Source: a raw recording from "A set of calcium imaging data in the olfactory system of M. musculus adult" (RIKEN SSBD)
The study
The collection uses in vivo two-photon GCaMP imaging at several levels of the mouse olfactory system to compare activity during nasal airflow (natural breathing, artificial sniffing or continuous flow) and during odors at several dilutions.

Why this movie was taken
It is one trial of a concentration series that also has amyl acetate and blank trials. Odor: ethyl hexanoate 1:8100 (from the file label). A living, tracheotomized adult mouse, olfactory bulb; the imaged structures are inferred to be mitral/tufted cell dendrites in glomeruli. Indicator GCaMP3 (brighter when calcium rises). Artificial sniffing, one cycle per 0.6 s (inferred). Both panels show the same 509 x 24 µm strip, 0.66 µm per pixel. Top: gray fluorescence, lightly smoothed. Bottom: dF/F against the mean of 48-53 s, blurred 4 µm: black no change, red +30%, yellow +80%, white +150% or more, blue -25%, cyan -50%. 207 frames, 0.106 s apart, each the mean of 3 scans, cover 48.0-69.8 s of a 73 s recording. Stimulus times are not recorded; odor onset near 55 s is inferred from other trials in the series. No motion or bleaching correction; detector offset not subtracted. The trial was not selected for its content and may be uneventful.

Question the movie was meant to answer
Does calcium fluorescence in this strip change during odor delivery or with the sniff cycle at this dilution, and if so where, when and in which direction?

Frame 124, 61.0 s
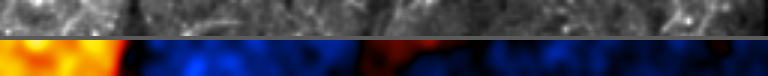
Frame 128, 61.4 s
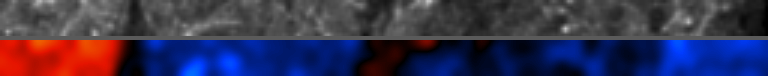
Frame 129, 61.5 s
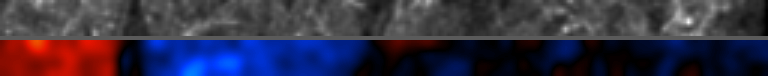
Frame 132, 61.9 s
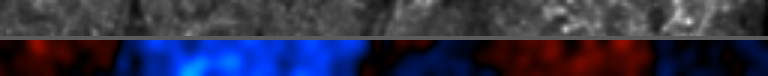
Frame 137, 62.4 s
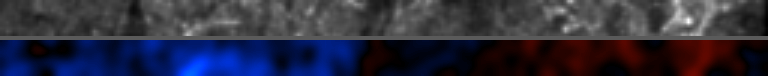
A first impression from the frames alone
Suppression deepens when the odor drive ends, and the broad glomerulus skips a sniff peak. Seen: this territory holds at about -8 to -17% during most of the odor response and lightens to about -5% at 61.1-61.2 s. As the responder collapses it falls to -20 to -24% (61.5-62.1 s). The fall fills the territory to both gaps. A sniff-timed high was due near 61.8 s but none appears, although the territory past the last gap peaks at 61.7-61.8 s. The next high reaches only about -12%, and the territory escapes at 62.9 s. Fading lateral inhibition from the responder should have relieved it, so this looks like a separate offset event. Inference: a wave of inhibition triggered at odor removal, off-active glomeruli outside the strip, or brief loss of its own receptor input. A pressure change at the odor valve is a non-neural alternative, but it would have to affect neighbours with opposite sign.

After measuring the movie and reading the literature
One odor-processing patch misses a sniff after odor
In one of four odor trials in a living mouse, one patch of the olfactory bulb missed its response to a single sniff just as the odor response ended, while its neighbours kept responding; why is not known.

First, what is missing. Receptor input, inhibition, nasal flow and valve times were not recorded, and no repeat of this dose was opened. Cause is therefore untested.

The reported event itself is real. Each artificial sniff brightens this territory shortly after its right-hand neighbour, which serves as a clock with a 0.598 s period. During weak ethyl hexanoate the territory is dimmer but still beats. It peaks at 61.12 s, then falls steadily to -24.5% at 61.97 s, as the leftmost responder collapses (half-fall 61.55 s). On that sniff its rise is 0.0 in both colour and gray panels, while the neighbour rises 24.6. The next two rises are 12.4 and 21.3; no-odor sniffs in this trial give at least 12.7, and 36 blank sniffs at least 10.5. The loss stops at the territory's borders.

Processing is unlikely to create this. Averaging three scans leaves over five frames per sniff, a 4 um blur cannot remove a beat across about 130 um, no frames repeat, and in-plane motion is at most 0.1 um.

The first reader described a deepening suppression. One exponential fits the fall, so a lost beat is enough; a wave of inhibition is not shown.

Is odor removal the cause? The exact event occurs in 1 of 4 odor trials. At 1:300 five sniff windows are flat, but only after two later beats, one of them large, and beats were already weak during that odor. At 1:100 beats stay weak, and after amyl acetate they grow. The strongest counter-evidence is a spontaneous lost beat in the same territory before odor in the amyl acetate movie: 1 of 79 no-odor sniffs. Coincidence is thus unlikely but not excluded. A beat delay I had taken as a sign of odor sensing persists after the odor and also appears with amyl acetate, so it no longer counts.

I favour a brief post-odor loss of sniff-driven excitation, at about 42%. The odor can drive this territory at 1:100, and published glutamate imaging links mitral/tufted suppression to reduced input. Inhibition from rebounding neighbours is close behind, since other territories rise on the very sniff that is lost.

Post-odor suppression and rebound of mouse glomeruli are in print. What remains as new is one lost airflow beat, in one trial of one animal. The probable source paper could not be read. Repeats with recorded valve times and receptor-terminal imaging would decide.

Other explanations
1. Active inhibition from rebounding glomeruli, about 29%. For: mid and right rise on the lost sniff; at 1:300 mid is active while broad is flat. Against: the right territory rebounds in step although also suppressed; after amyl acetate the right rebounds and broad beats grow. Inhibition was not recorded.

2. Spontaneous lost beat coinciding with offset, about 22%. For: the same territory, same borders and a larger following beat at 51.3-52 s in the amyl acetate movie, before odor. Against: 1 of 79 no-odor sniffs, roughly 1-3% for the first one or two offset sniffs; this rate rests on a single event, and the offset test was chosen after seeing the dip.

3. Valve pressure or nasal-flow transient, about 5%. Against: neighbours beat on time and the blank is clean. It is unknown whether the valve switched in the blank; no flow record.

4. Motion, focus, bleaching or display, about 2%. Against: shifts at most 0.1 um, neighbours keep structure (slopes 0.94-1.07), gray and colour panels agree, recovery within 1 s. Axial motion was not measured directly.

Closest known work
Nearest: PMC13066794 (opened in passages). Mouse mitral/tufted glomeruli show post-odor patterns anticorrelated with odor patterns, including suppression after offset and rebound. Same: post-odor suppression and rebound in glomeruli. Differs: here one territory is low both during and just after odor, resolved sniff by sniff. They state that dose scaling is untested. Left as new: one lost airflow-driven beat, in one trial.

PMC8059884 (opened in passages): mitral/tufted suppression tracks reduced glutamate; no lost sniff at offset in the passages read.
PMC6397952 (opened in passages): some mitral/tufted cells signal concentration increments or decrements within one sniff; spikes.
PMC3578271 (opened in passages): OFF calcium increases in 3% of responding juxtaglomerular cells and 2% of glomerular regions; a possible inhibition source.
PMC4585128 (opened in passages): habituation after 30 s of odor is mainly peripheral; odor responses tested, not air-driven beats.
PMC7378796 (opened in passages): sniff-locking of receptor and projection neurons; context.
PMC3610170 (opened in passages): apparent offset responses can come from sniff changes; here neighbours beat on time.

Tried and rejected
Motion and duplicate frames (an earlier version, a check, returned no output). A stopped or shifted sniff clock. Partial-area or edge effect. Blank-trial dip. Separate deepening event: one exponential suffices. Colour decoding error: the gray panel gives the same lost beat. Beat delay as proof of odor sensing: dropped, because it persists after odor and also appears with amyl acetate. A 'first clean sniff' rule for both doses: dropped, because 1:300 loses beats only later.

